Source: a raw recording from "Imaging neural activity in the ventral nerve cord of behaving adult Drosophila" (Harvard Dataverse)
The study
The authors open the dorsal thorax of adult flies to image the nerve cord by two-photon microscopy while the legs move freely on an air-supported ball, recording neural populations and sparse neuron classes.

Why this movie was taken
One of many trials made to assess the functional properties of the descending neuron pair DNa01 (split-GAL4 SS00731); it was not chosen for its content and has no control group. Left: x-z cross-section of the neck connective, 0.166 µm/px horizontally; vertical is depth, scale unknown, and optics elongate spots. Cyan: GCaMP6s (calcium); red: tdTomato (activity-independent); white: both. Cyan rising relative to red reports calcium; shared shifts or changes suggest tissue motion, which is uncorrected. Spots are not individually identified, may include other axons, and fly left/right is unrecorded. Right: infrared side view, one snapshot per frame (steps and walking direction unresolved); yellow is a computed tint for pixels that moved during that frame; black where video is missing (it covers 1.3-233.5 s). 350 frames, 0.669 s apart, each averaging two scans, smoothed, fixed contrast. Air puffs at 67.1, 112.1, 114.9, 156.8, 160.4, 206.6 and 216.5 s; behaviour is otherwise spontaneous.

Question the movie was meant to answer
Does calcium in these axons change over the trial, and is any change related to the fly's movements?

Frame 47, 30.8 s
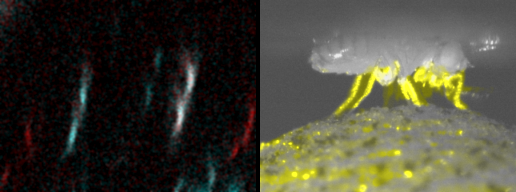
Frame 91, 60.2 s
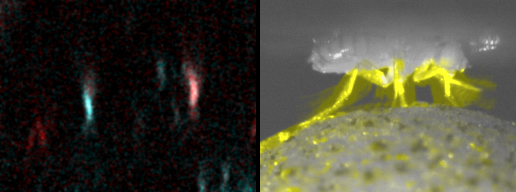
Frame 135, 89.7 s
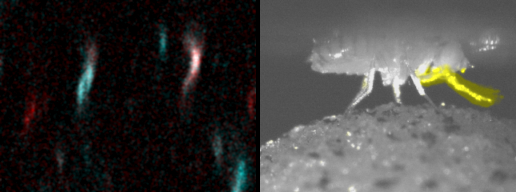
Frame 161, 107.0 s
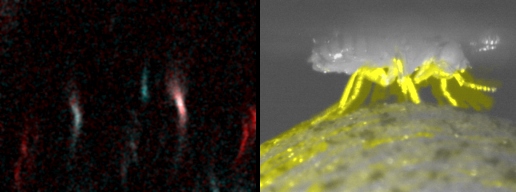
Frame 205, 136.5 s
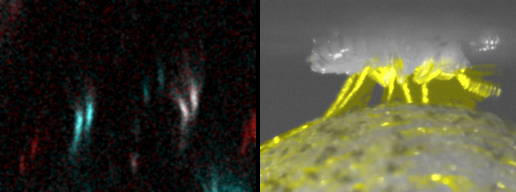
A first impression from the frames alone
The two axons exchange calcium in opposite directions within walking bouts. Frames: the GCaMP/tdTomato ratio rises in one axon as it falls in the other at about 5-13 s, reverses by 26 s, and is opposed again at 120-130 and 142-153 s. Examples are 12.7 s (dual-marker axon tdTomato-tinged, partner GCaMP-dominated) against 19.4 s (dual-marker axon near balance). Known: rotation follows the right-left difference in DNa01 firing (PMC12279373). Inference: a steering signal rides on a shared walking drive. Shared tissue motion should not push the two ratios in opposite directions, although a tilt of the section could in principle do so.

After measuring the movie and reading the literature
Paired steering axons partly diverge while walking
While a fly walks, calcium in its two main neck axons varies partly independently; clear opposite changes are rare in this trial and frequent in only one of three other trials, fitting neurons already reported to carry both walking and left/right turning signals.

DNa01 neurons come as one left and one right cell. If each helps steer toward its own side, their calcium should rise together in walking and separate in turns. The first reader saw the two main axons trade brightness, relative to the red marker, within walking bouts.

The test that matters, difference against ball yaw with known left and right, cannot be run: neither is supplied, and my yaw estimate from motion blur failed. What follows concerns calcium only.

One named episode holds. From 2-5 to 10.5-13.5 s one axon's log2 ratio rises from 0.90 to 1.64 while its partner's falls from 0.19 to -0.55, with steady ball movement. Green itself moves oppositely (+0.66, -0.44), but red rises in the falling axon by 0.30, about 40% of its drop. By 24-28 s the partner recovers through green; the first axon's fall is more than half red. Two other episodes fail: at 122-131 s the partner's fall is entirely red, and at 142-153 s one axon drops as the fly slows while the other is nearly flat.

Across this trial, walking activity in the two axons is uncorrelated (r = 0.08). Of 13 large 3-s steps 8 are opposed, no more than chance, and only 3 oppose in green. Fly 2 gives 3 of 6 and 2 of 10, the latter trial showing significant co-variation (r = 0.36). Only fly 4 shows a real see-saw: r = -0.65, 44 of 45 steps opposed, all 44 in green. So exceeding chance is true of 1 of 4 movies, from three flies.

Could the processing make this? Averaging two scans and smoothing blurs time and space but acts on both axons alike. Undoing a fixed gamma is approximate. Clipping affects the brightest green pixels in flies 1 and 2 and may flatten peaks; it cannot produce opposite green changes. Motion clearly contaminates the ratio in the main trial. It does not explain the difference signal overall, which agrees between axon halves in all four movies and is poorly predicted by position and shape.

The side view predicts the difference marginally in fly 4 and not in the other three movies. Steering is therefore inferred from print, where it is well established. The source paper reports left and right A1 (DNa01) activity as not highly correlated (r = 0.53), linked to forward walking, with unilateral events accompanying turns to that side. PMC12778575 computed the right-left difference in walking flies and found it linear with rotation; PMC12279373 found a similar relation in paired recordings. This is an ordinary, and in this trial weak, instance of the paper's own result.

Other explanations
1. Motion, focus or depth changing the ratio. Partly upheld: red rises account for about 40% of R's fall at 2-13 s and all of it at 122-131 s, and axon R moved up about 12 px between those first windows. Against as full cause: green moves oppositely at 2-13 s, green-only opposition is strong in fly 4, and position/shape predict little (CV R2 <= 0.10). About 10% as sole cause; certain as a contributor in main.
2. Speed or slowing, side-specific, rather than yaw. For: R's drop at 146-150 s comes as movement halves. Against: ball movement is steady (0.83-0.91) at 5-28 s. About 10-15% as sole cause.
3. Neighbouring axons in an ROI. Fly 4's right axon has a red-only neighbour; core-only ratio gives -0.65 against -0.71 with it. In main the middle cyan spot is at 0.17 and 0.19 at 10.5-13.5 and 24-28 s, though noisy at 2-5 s (0.25±0.10). About 3%.
4. Display clipping. Among the brightest 4% of pixels in each axon window 3-5% of green is saturated on average, up to 27-48% in the worst frames of flies 1 and 2. It compresses peaks and may weaken walking correlations; it cannot make one axon's green rise as the other falls. Fly 4's left axon is not clipped.
5. Chance pairing of semi-independent signals: sufficient for the number of opposed steps in 3 of 4 movies, not in fly 4.

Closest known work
PMC6197219 (source; opened, passages): same neurons, preparation and dataset; weak L/R correlation, walking drive, unilateral events with turning. Differs in not splitting walking frames in the text read.
PMC12778575 (opened, passages): nearest for the proposed test. DNa01 calcium imaging, n = 10 flies; right-left difference linear with rotational velocity in walking-only frames; right+left sum compared between walking and not walking. Differs in indicator and in having measured yaw.
PMC12279373 (opened, passages): electrophysiology; rotation follows right-left firing difference in DNa02, similar in dual DNa01 recordings (Fig. 3 suppl. 2); a DNa02 pair anticorrelated during turning; 'see-saw' model. The first reader's citation is accurate.
Left as new: nothing beyond the fly 4 strength of opposition in one trial.

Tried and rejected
1. Signed ball yaw from motion-blur direction in side-view snapshots: walking eigenvalues were near those of still frames and the estimate was unstable. Correlations with L-R were inconsistent between movies: up to -0.45 in fly 2 16:00, up to 0.26 in fly 4, none usable in main (17 frames). Neither for nor against steering.
2. Predicting L-R from the side view, blocked CV: r = -0.23, 0.04, 0.17 (all below null 95th percentile) and 0.29 in fly 4 (null 0.26). The same features gave r = 0.34-0.55 for the L+R sum, for which no shift null was run.
3. Geometry regression including mask area gave CV R2 0.62 in fly 4, 0.22 in fly 2 16:41, 0.07 in main, -0.01 in fly 2 16:00. Mask area depends on brightness in green, so it was dropped; then R2 <= 0.10.
4. First-draft statement that red changes little in the main windows: withdrawn after the channel split.
5. Left/right identity: not recorded, not attempted.

